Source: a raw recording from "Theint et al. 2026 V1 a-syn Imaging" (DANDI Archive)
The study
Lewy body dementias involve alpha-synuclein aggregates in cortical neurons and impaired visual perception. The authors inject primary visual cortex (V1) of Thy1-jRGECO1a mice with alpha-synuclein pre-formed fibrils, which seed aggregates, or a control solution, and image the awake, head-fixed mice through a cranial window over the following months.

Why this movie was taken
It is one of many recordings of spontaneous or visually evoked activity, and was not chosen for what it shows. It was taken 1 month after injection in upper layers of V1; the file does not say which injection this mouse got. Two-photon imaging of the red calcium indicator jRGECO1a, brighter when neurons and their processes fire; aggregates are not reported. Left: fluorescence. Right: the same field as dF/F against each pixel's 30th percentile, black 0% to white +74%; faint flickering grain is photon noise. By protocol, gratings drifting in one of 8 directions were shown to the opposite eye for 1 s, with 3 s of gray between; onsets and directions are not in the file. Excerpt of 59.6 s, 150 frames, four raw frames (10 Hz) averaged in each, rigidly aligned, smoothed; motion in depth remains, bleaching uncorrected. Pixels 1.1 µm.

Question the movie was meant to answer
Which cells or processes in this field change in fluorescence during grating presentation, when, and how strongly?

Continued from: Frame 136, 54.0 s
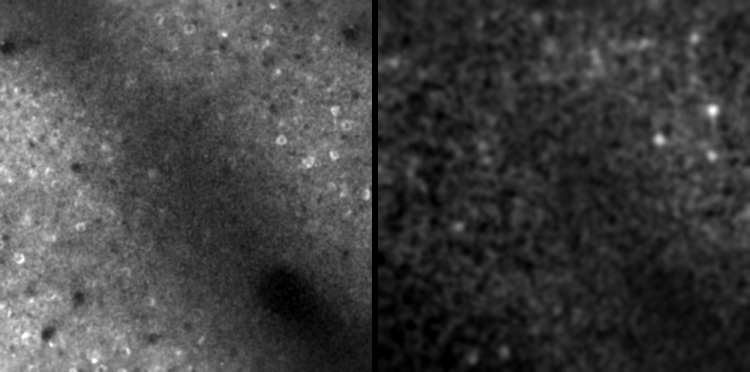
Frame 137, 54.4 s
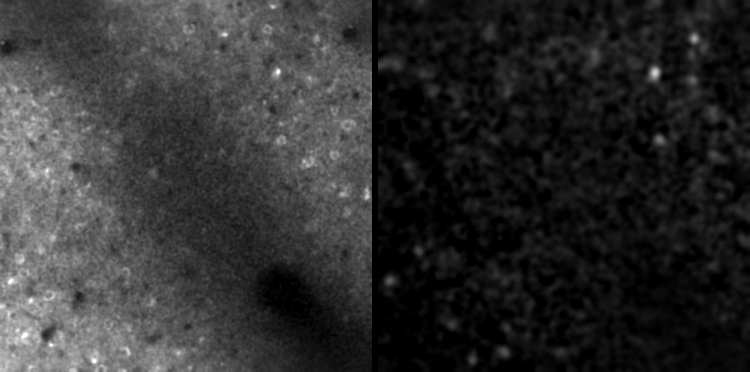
V1's broad rise falls back to a low level as the grating nears its end, leaving a few right-flank neurons lit, one of them newly bright. Neuropil is still at least faintly above baseline over most of the field, and much of the loss within 0.4 s is stray display light switching off, since the vessel lumen dims at the same time. A sharp left-flank ring seen at 54.0 s also fades.

The three neighbours part ways. The brightest has lost most of its signal and the lower one fades almost as far; both falls suit the fast decay of jRGECO1a after a short burst. The one nearest the shadow only partly dims and keeps its ring, so it probably went on firing. The candidate soma higher on the right flank is still well raised, as in its earlier responses.

Above them, a soma already in view and faintly raised at 54.0 s brightens by about 60% as neuropil sinks. It is the high right-flank cell that also rose during gratings at 2.0 and 22.0 s, so a late visual response is plausible. It saturated at 17.2 s before a grating, however, and is therefore not visual alone.

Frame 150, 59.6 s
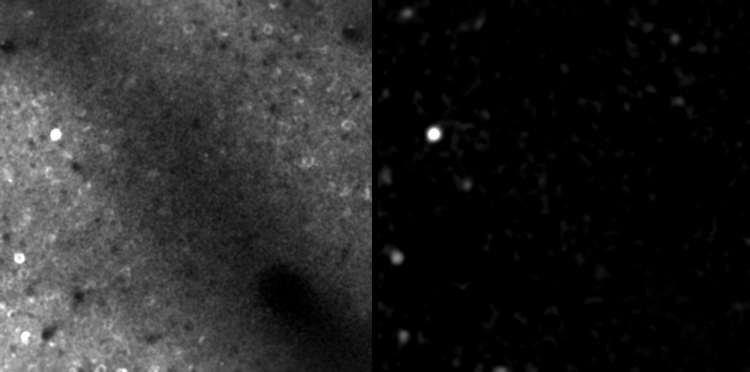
V1 ends the recording with sparse, strong firing in single neurons. A left-edge soma lights at 54.8 s, just after a grating's inferred offset, with a brief broad rise in neuropil; the same cell followed several earlier gratings in this way. The right-flank neuron that burst at 36.4, 41.6 and 45.2 s saturates once more at 55.2 s with a faint process beside it and fades through 55.6–56.0 s, again outside a grating.

A left-flank soma that fired repeatedly from 4.0 to 8.4 s is strongly raised at 56.0 s, largely lost by 56.8 s, and saturates at 59.2–59.6 s. Its growth over two frames and its much greater brightness the second time favour real firing over refocusing, although neuropil is nearly dark. A lower-left ring visible through most of the interval also brightens at 59.6 s.

The last grating is inferred at about 57.6–58.6 s. Neuropil rises only modestly, at 58.0–58.4 s, and the candidate soma high on the right flank barely responds. An upper-left soma saturates at 57.2–57.6 s, starting just before it. The final burst comes after the offset, so spontaneous, arousal-linked or offset firing remains likely.

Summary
Excitatory neurons in upper-layer V1 fire sparsely. Spikes admit calcium and brighten jRGECO1a in somata, while unresolved dendrites and axons report shared local activity as neuropil. Over the minute, small ensembles replaced one another. Gratings can be timed from the recording itself: the lumen of a large vessel, which holds no indicator, brightened in a step for about 0.8–1 s every 4.0 s, first at 1.6 s, in all 15 cycles. Stray display light is the simplest cause. Broad rises came with gratings near 2.0, 9.6–10.0, 13.6–14.0, 22.0, 38.0–38.4, 42.0 and 54.0 s, but others began before gratings (1.2, 4.4, 8.8, 36.8 s) or between them (39.6 s). One right-flank neuron with a probable proximal dendrite burst at 36.4, 41.6–43.2, 45.2–45.6, 46.8–47.2, 53.6 and 55.2 s; a left-edge neuron fired at 0.8–1.2 and 32.8–33.6 s, and a left-flank neuron at 4.0–8.4 and 59.2–59.6 s.

Diffuse signal also dipped below baseline (31.2–32.0 and 43.2–44.0 s most deeply, by about 8–18%). A depth shift is best supported at 37–40 s, when the soma pattern changed most; elsewhere quieter neuropil or blood volume are equally possible. Because the signal halves within about 0.11–0.18 s in Thy1-jRGECO1a mice [PMC6181368], a fall within one 0.4 s frame needs no depth shift, and brightness lasting a second means continued spikes.

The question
Partly answered. Gratings probably run at about 1.6–2.6 s and every 4.0 s after. Averaged over the cycles, diffuse signal peaks at 2.0 s in the cycle, about 9% above the preceding gray. Roughly half of that is stray light, so the neuropil response itself is a few per cent. This 4 s locking is absent from two black-screen recordings of the same mouse. Against local surroundings, which cancels stray light, 10 of 168 candidate somata rise reliably during gratings, where shuffled cycles give at most about 2. The clearest is a soma high on the right flank: it rises by 20–70% in 10 of 15 gratings and never by more than 12% outside the windows during and just after gratings. The right-edge neuron tends to fire just after gratings end. The strongest bursts, those of the right-flank neuron, reach at least +74% dF/F but are mostly not locked. Which direction each cell prefers cannot be read, since directions are missing.

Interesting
First, some neurons seem to mark the end of a grating. A left-edge soma peaked 0.2–0.6 s after offset at 2.8–3.2, 10.8–11.2, 22.8–23.2 and 54.8 s. It could be an offset response tuned to certain directions, or firing linked to arousal; four events in 15 make my confidence moderate to low. Many repeats per direction with logged onsets would test it.

Second, one right-flank neuron was almost silent for 36 s, apart from a brief flare at 13.6 s, and then burst at least six times in 20 s, once (43.2 s) while everything around it was darkening. Its excitability or input may have changed, or a depth shift near 37–40 s may have centred it in focus. I am confident of the bursts, not of why they began. Multi-plane imaging with pupil and running records would separate these; nothing here links it to aggregates or to either injection.

Third, broad rises were often followed by dips (13.6–15.2, 38.0–40.4, 42.0–44.0 s). Neuropil may fall quiet after a response, or dilating vessels may absorb light: in mice expressing calcium-insensitive GFP, gratings lowered apparent fluorescence in V1 [PMC12119086]. I am fairly sure of the sequence, not its cause. A calcium-independent reference channel and vessel-diameter measurements would test it.

